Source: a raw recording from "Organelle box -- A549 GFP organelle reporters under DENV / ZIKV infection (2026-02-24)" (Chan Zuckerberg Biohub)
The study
Live A549 human lung adenocarcinoma cells, each well carrying one GFP-tagged organelle marker, were imaged in 3D every 6 h on a spinning-disk confocal, in two uninfected wells, one well given dengue virus and one given Zika virus. With this marker there are 9 Zika, 9 dengue and 17 uninfected fields. They were collected as a general survey, and this field was not chosen for what it shows.

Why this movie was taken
It is one field of the Zika well, D5. Left panel: GFP-tagged RAB11A, a marker for recycling endosomes, as a maximum projection that may not span the whole cell depth, shown with gamma 0.7; the brightest parts can saturate. Right panel: label-free phase of the same field, one plane. The scale is 0.352 µm per pixel. There are only 4 frames, at 0, 6, 12 and 18 h after the first frame; filming began a few hours after virus was added, exact delay and dose not given. No channel reports which cells are infected. Cells can move, divide or detach unseen between frames. There is no added correction for bleaching, drift or focus. Fields of one well may overlap and are not independent replicates.

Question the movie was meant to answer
Do the RAB11A signal and the cells' appearance in phase change over 18 h in a Zika-exposed well, and if so how, compared with dengue and uninfected wells?

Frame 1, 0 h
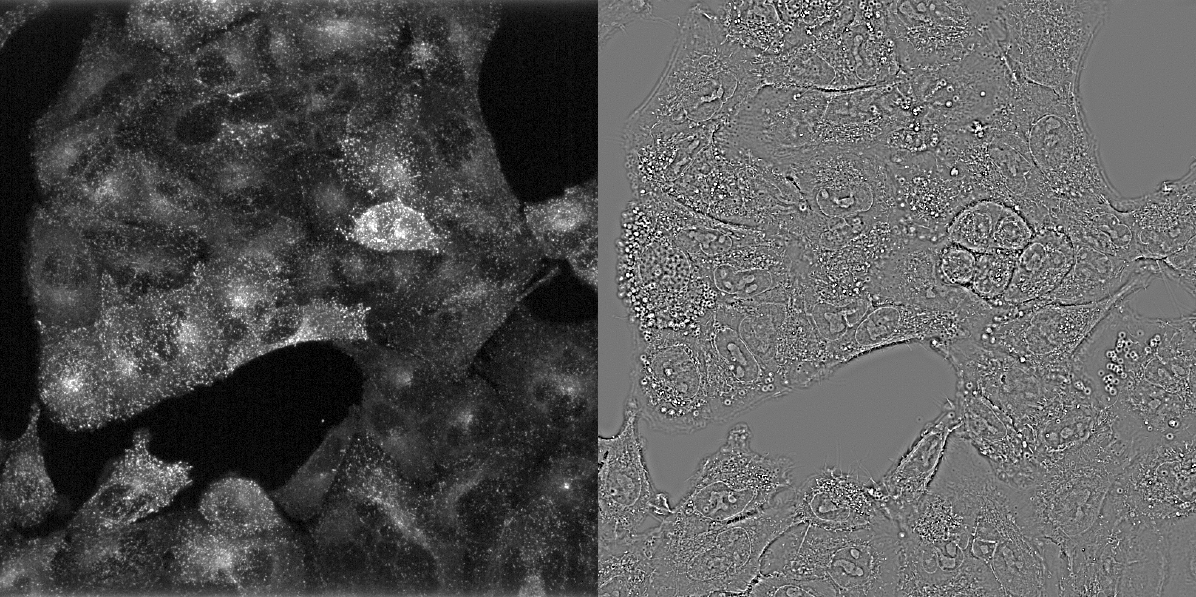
These A549 cells form a spread epithelial sheet, and each sorts its membrane traffic through recycling endosomes. RAB11A, a small GTPase, sits on these compartments when GTP-bound and recruits effectors and motors that carry receptors and adhesion proteins back to the surface, usually from a store near the microtubule-organizing centre. Zika virus enters by endocytosis, then replicates and assembles on ER membranes. Its new particles leave through the secretory route, and work on the related West Nile virus implicates recycling endosomes in particle transport. The experiment asks whether infection disturbs this traffic or the cells' form.

At this first time point recycling looks ordinarily organized: RAB11A marks many separate puncta across the cytoplasm and out to the free edges, with brighter juxtanuclear accumulations in many cells. Diffuse signal between the puncta may be cytosolic RAB11A or out-of-focus vesicles. Marker level differs widely between neighbours. The brightest body, part of a compact cluster, holds two nuclei in phase with a RAB11A store beside each, so it is probably two closely joined cells or one binucleate cell; thickness as well as expression may add to its brightness. In phase, most cells are flat and attached, with clear nuclei and nucleoli. A few already carry crowded, round, refractile bodies, perhaps lipid droplets, vacuoles or small surface blebs. With virus already present for hours and no infection reporter, these cannot be assigned to Zika, and this is not a pre-infection baseline.

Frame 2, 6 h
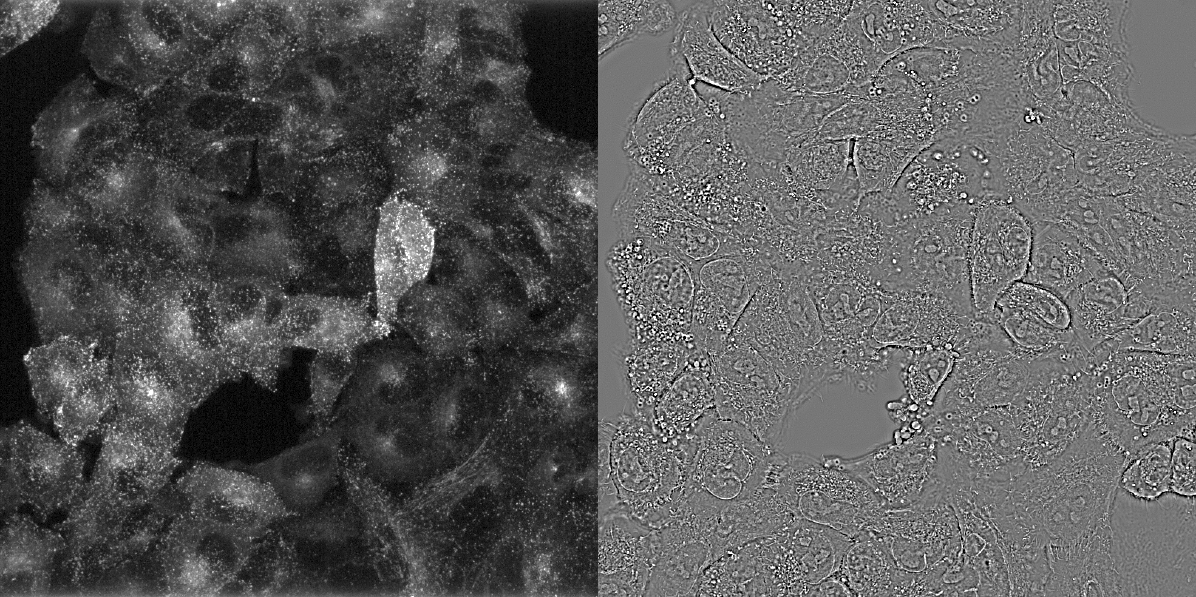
The sheet is closing its gaps while recycling stays organized. The central gap has shrunk from about 3,000 to 1,000 µm² and lost its tapering arm, and cells have also advanced into the other bare spaces around the sheet. Narrowing from several sides argues for cell spreading and migration, perhaps helped by division, rather than stage drift. In A549 cells the RAB11 effector RCP promotes migration [PMC5739595]; puncta reaching the free edges here fit such a role but do not test it.

RAB11A still marks scattered puncta and juxtanuclear stores, with no sheet-wide collapse or enlargement. The compact cluster has rearranged, and the brightest body, probably the two-nucleus one of 0 h, has lengthened. A lengthwise line of RAB11A now runs down its middle, which favours two cells lying side by side with a shared high marker level over one binucleate cell.

A small cell at the gap edge now bears round refractile protrusions with little RAB11A, possibly blebs from retraction or injury. Vesicle-crowded cells persist at the left margin. Neither can be attributed to Zika, since cells packed with refractile granules and small blebbed bodies also occur in uninfected wells.

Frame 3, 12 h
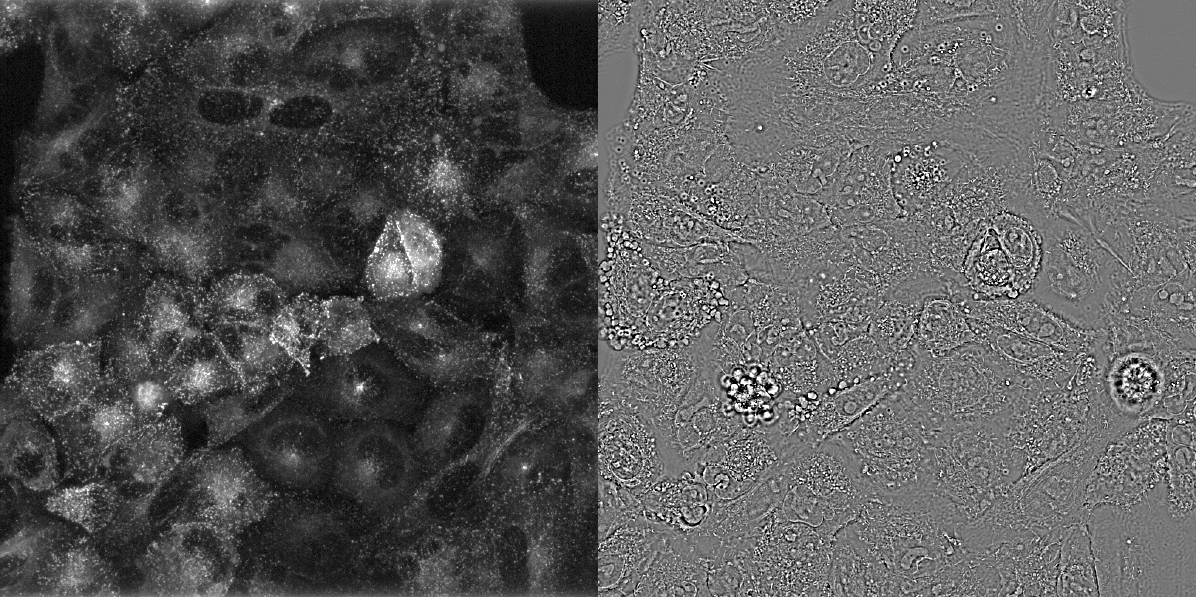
The sheet has nearly sealed its central gap, leaving an opening of only about 30 µm² where cells spread in from several sides. This supports the earlier reading of active closure.

Recycling endosomes remain punctate. Several weakly labelled cells beside the closed gap show a single juxtanuclear focus, as weakly labelled cells already did at 0 and 6 h, so this is the usual store near the microtubule-organizing centre rather than a new gathering. Some brighter neighbours carry puncta along their contacts, which could reflect delivery to new junctions. The brightest pair has shortened and rounded up together, with a clear RAB11A-lined boundary between its two bodies. Since two nuclei were visible from 0 h, no division in this interval is needed to explain it.

Beside the former gap, a cell has rounded into a cluster of large blebs with its RAB11A condensed into a compact mass, probably dying. A second rounded, coarsely granular body on the other side of the sheet shows no distinct RAB11A of its own, so it is more likely a detached or dying cell lying above the sheet, perhaps outside the projected depth, than a labelled cell entering mitosis. The refractile cell at the left margin now shows two nuclei where one large outline was seen at 6 h, suggesting nuclear division or nuclei that had overlapped. Bodies a few micrometres wide ring its edge with little RAB11A, so they are unlikely to be enlarged recycling endosomes. A few sharp, crescent-shaped clear spaces have begun to appear beside nuclei in a compact cell at the lower left of the sheet.

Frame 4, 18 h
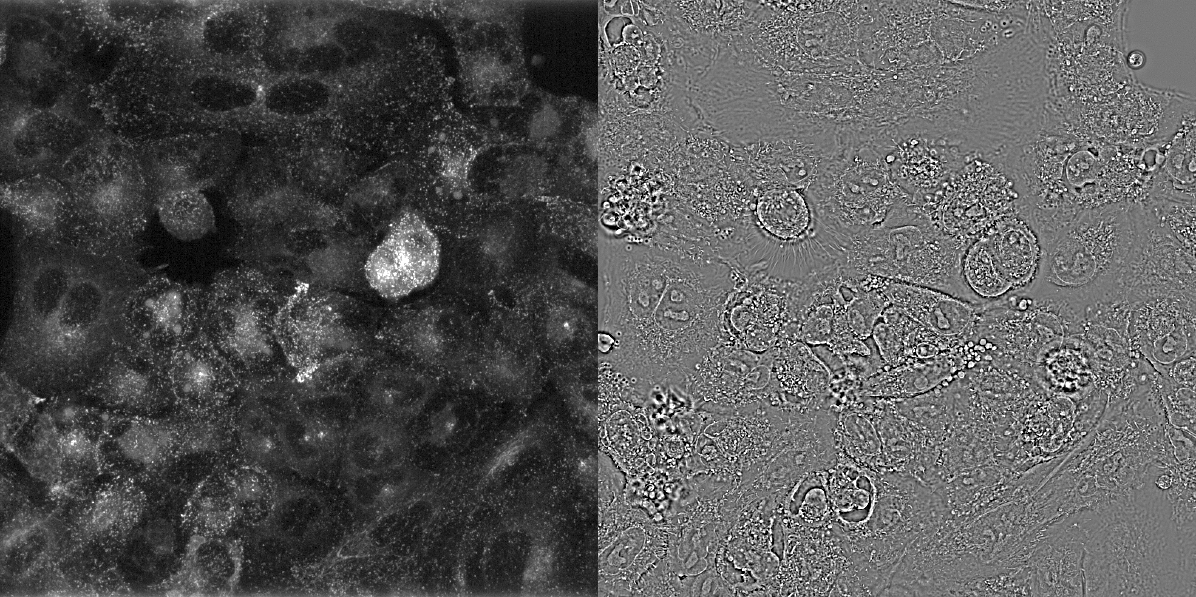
Damage and large clear spaces now spread through the sheet while recycling keeps its usual layout. In phase, sharp-edged, crescent-shaped spaces roughly 5–15 µm long lie against rounded nuclei or cell bodies in several cells of the cluster and below it. They still carry RAB11A signal well above bare substrate in the projection, so they are not open holes in the sheet. They could be large vacuoles, clefts round retracting cell bodies, or cell-in-cell spaces. In other cells Zika drives vacuolation of the ER [PMC6971992], but nothing here marks infection or the ER.

The sheet has closed its small central opening, but a new bare patch of about 500 µm² surrounds a cell that has rounded up beside the cluster. Fine fibres radiate from it, fitting retraction fibres, so it is probably entering mitosis, with its RAB11A dispersed as many puncta; early detachment is possible. The brightest pair remains tightly rounded together.

Most flat cells keep scattered puncta and juxtanuclear stores, so recycling has not collapsed. Several clustered cells have gained smooth, round RAB11A bodies about 2–5 µm wide, perhaps swollen compartments, or blebs and fragments taken up or lying on top. The compact RAB11A mass of the dying cell is no longer seen, although out-of-focus refractile clumps lie 30–40 µm away and could be its remains. At the left margin, the weakly labelled cell once ringed with refractile bodies has instead spread flat with two clear nuclei and few bodies. The clumps near it lie over cells whose RAB11A looks ordinary, so its bodies may have been shed rather than the cell killed.

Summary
RAB11A-positive recycling endosomes return internalized receptors and adhesion proteins to the cell surface, and in other cells this traffic supports migration and division. Here A549 cells closed most of their central gap between 0 and 6 h, from about 3,000 to 1,000 µm², and nearly all of it by 12 h, spreading from several sides. Through 18 h most cells kept scattered RAB11A puncta and juxtanuclear stores, so recycling compartments neither collapsed nor swelled across the sheet. Single bright foci in weakly labelled cells were present from 0 h and did not sharpen consistently. Strong marker differences between cells persisted. The brightest body already held two nuclei at 0 h, lengthened by 6 h, and was a tightly rounded pair at 12 and 18 h. Individual cells were damaged: one at the gap edge bore refractile protrusions at 6 h, and a severely blebbed, probably dying cell sat nearby at 12 h. By 18 h, sharp crescent-shaped clear spaces had appeared in several cells and refractile clumps lay on the sheet. Another cell rounded at 18 h with retraction-like fibres, probably entering mitosis.

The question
RAB11A changes little; phase changes clearly and late. Relative RAB11A puncta contrast is flat through all four frames and similar in the other fields compared: two more from the Zika well, one dengue and two uninfected. Round RAB11A bodies a few micrometres wide are a local change, mostly at 18 h. Mean signal falls by about a fifth, which cannot be separated from bleaching, focus or cell spreading. Gap closure occurs in every well, so it is not a virus effect. In phase, the share of cell area with very strong contrast (clumps, rounded cells, cleft edges) rises here from about 3% at 0 and 6 h to 5% at 12 h and 9% at 18 h. It also rises to about 7% in both other Zika fields, but ends at 1–2% in the dengue and uninfected fields, below where each began. Crescent-shaped clear spaces accompany this in all three Zika fields and are not evident in the two uninfected ones. This favours a late Zika-associated change in cell form without a general change in recycling-endosome layout. It remains an association: infected cells are unmarked, fields of one well may overlap, only part of the fields was compared, and one well per virus leaves virus and well effects confounded. Blebbed cells and a rounded cell with retraction fibres also occur without virus.

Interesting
A broad, flat cell in the upper sheet has two neighbouring nuclei, seen as RAB11A-poor ovals in all four frames, with a bright RAB11A focus between them at 12 and 18 h. If these are the same nuclei, 18 h is long for daughters waiting at a midbody, so a binucleate cell with a shared centrosomal store is likelier, although a faint phase line between them at 0 and 6 h could be a cell border. Membrane, centrosome and midbody labels would decide.

The brightest pair looks nested in phase at 12 h and pressed together at 18 h. Entosis, one cell entering another, is a low-confidence alternative to two cells staying adhered since 0 h; in other epithelial cells entosis can occur while attached, driven by mitosis [PMC5505699]. Membrane-labelled 3D imaging every few minutes would test it.

A left-margin cell ringed with refractile bodies from 0 to 12 h appears by 18 h as a flat cell with two nuclei and few bodies, while clumps lie nearby over other cells. It may have shed or lost its bodies and survived; I am fairly sure of its continuity from position and weak, diffuse RAB11A, but not certain across 6 h gaps. The late clear spaces are the better candidate for the ER-derived vacuoles Zika causes in other cells [PMC6971992]. ER, lysosome and lipid dyes with viral-antigen staining would help.

